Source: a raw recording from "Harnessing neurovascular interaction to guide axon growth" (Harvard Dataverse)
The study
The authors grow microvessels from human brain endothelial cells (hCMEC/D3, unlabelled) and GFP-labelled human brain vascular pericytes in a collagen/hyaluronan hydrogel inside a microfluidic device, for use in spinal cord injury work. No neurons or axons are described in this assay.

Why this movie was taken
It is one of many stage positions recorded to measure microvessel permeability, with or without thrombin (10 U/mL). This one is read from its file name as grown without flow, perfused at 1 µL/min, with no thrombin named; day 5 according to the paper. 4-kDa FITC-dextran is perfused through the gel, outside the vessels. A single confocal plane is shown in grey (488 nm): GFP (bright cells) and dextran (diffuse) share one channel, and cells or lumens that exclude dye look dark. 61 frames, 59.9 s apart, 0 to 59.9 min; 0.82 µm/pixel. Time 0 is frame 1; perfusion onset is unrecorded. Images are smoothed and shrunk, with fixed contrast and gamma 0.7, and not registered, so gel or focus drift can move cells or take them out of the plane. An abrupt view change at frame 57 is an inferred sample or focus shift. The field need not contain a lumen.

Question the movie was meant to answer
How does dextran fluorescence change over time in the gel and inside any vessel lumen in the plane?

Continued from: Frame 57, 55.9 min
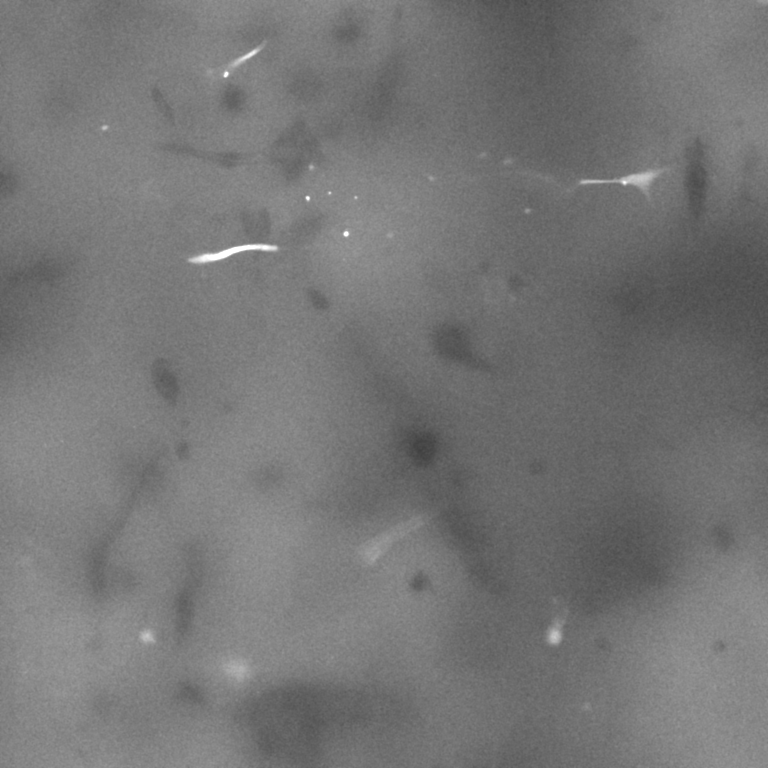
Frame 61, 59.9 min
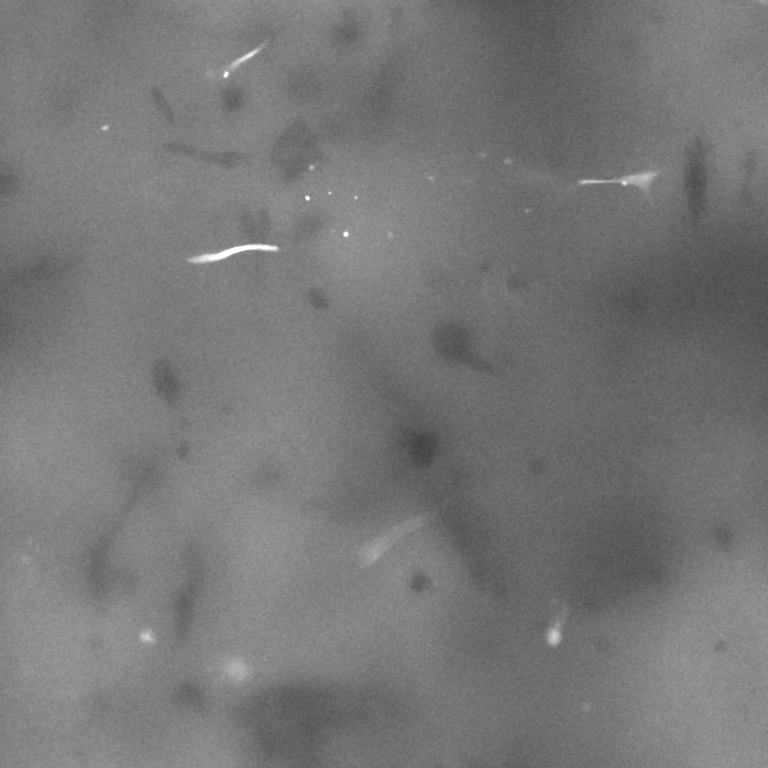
The gel holds nearly steady at this new depth: dextran gains only about 1% over four minutes. This fits the plateau seen in the earlier plane, though the window is too short to exclude slow filling.

The unlabelled cells, including the tailed cell and the spindle near the triangular pericyte, still exclude dye, consistent with intact membranes. The slender pericyte keeps its shape and place. The triangular one's bright area shrinks by about a third, yet its faint distant process keeps its brightness and its outline stays put. Residual focus drift through a thin cell body explains this better than retraction. The shadow beside the slender pericyte is two-lobed from the start of this plane and stays so, which gives no evidence of division. The dim band and dark patch rise only as much as the gel around them, again as a shadow or fixed dye-excluding material would.

Over the hour, the movie shows a small tracer loading an open matrix, fast at first, then slowly, then levelling off, around cells that stay dark. No lumen is resolved at either depth, so this field gives no measure of vessel permeability.

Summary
Human brain endothelial cells and GFP-labelled pericytes share a hydrated collagen/hyaluronan gel, and 4-kDa dextran is supplied from outside any vessels. At 0 min the gel is nearly black and pericyte GFP dominates. Dextran lightens the matrix faintly by 3 min and clearly by 4 min, as the whole gel shifts by about 4 µm and then eases back. Dye comes from one side: gel nearest the brightest spindle-shaped pericyte reaches half its final signal at about 9 min, the opposite corner at about 14 min. Loading is fast to about 10 min, slows through 22 min, continues at roughly 1% a minute, then stops at about 46 min. This fits a small tracer entering an open mesh by diffusion, probably with some flow. The abrupt stop, shared with another position in the device, suggests a change in supply. The rising dye reveals unlabelled, probably endothelial cells, including a bent strand and a spindle beside beaded GFP. They stay dark, which suggests intact membranes and little uptake. The pericytes mostly keep their form, with small changes attributable to focus drift and no clear migration. At 55.9 min the plane jumps to another depth. There, dextran rises only about 1% by 59.9 min and other unlabelled cells also exclude it.

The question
The movie answers this partly. For the gel, dextran fluorescence rises quickly at first (to about 10 min), about 15% from 22 to 29.9 min, 10% to 37.9 min, 8% to 45.9 min, and less than 1% to 53.9 min. A dim band and a dark patch do not lag: they fill on the same schedule as their neighbours but keep a fixed fractional deficit, and they persist after the depth change. A shadow, possibly from a device structure, explains that better than slow-filling gel, though large out-of-plane dye-excluding material remains possible. The 59.9 min plane cannot extend the earlier intensity curve.

For vessel lumens, it gives no answer. The bent strand at 29.9 and 53.9 min excludes dye, but no wall around a lumen is resolved. Dark cells show exclusion by cells, not a tight endothelial barrier, so permeability cannot be measured here.

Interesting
The bent strand stays dark and holds its course for most of an hour. A pale slit just past its bend keeps a nearly constant brightness relative to the gel. The strand could be overlapping or forked cell processes, a solid endothelial cord that has not hollowed, or a lumen too narrow to resolve. Exclusion is fairly certain, but identity and hollowness are not. A z-stack with CD31 and ZO-1 staining, plus a different-coloured dextran inside connected vessels, would distinguish them.

Beaded GFP lies against a dark spindle-shaped cell. A pericyte may have fragmented there, or its vesicles may have been bound or engulfed by a neighbour. Proximity is clear; transfer is a guess, and the fall in punctate signal to about 38 min is probably focus drift. The branched pericyte shows the need for caution: its seemingly detached GFP piece proved to be joined by a fine thread once in focus. Membrane labelling, annexin V and z-stacks from earlier culture would test this.

Branched dark processes lie beside two spindle-shaped pericytes (29.9 and 53.9 min). They could mark early pericyte–endothelial contact, though chance overlap or unlabelled pericyte processes are possible. My confidence is low to moderate. N-cadherin and endothelial staining, with contact frequency compared against randomised positions, would test it.

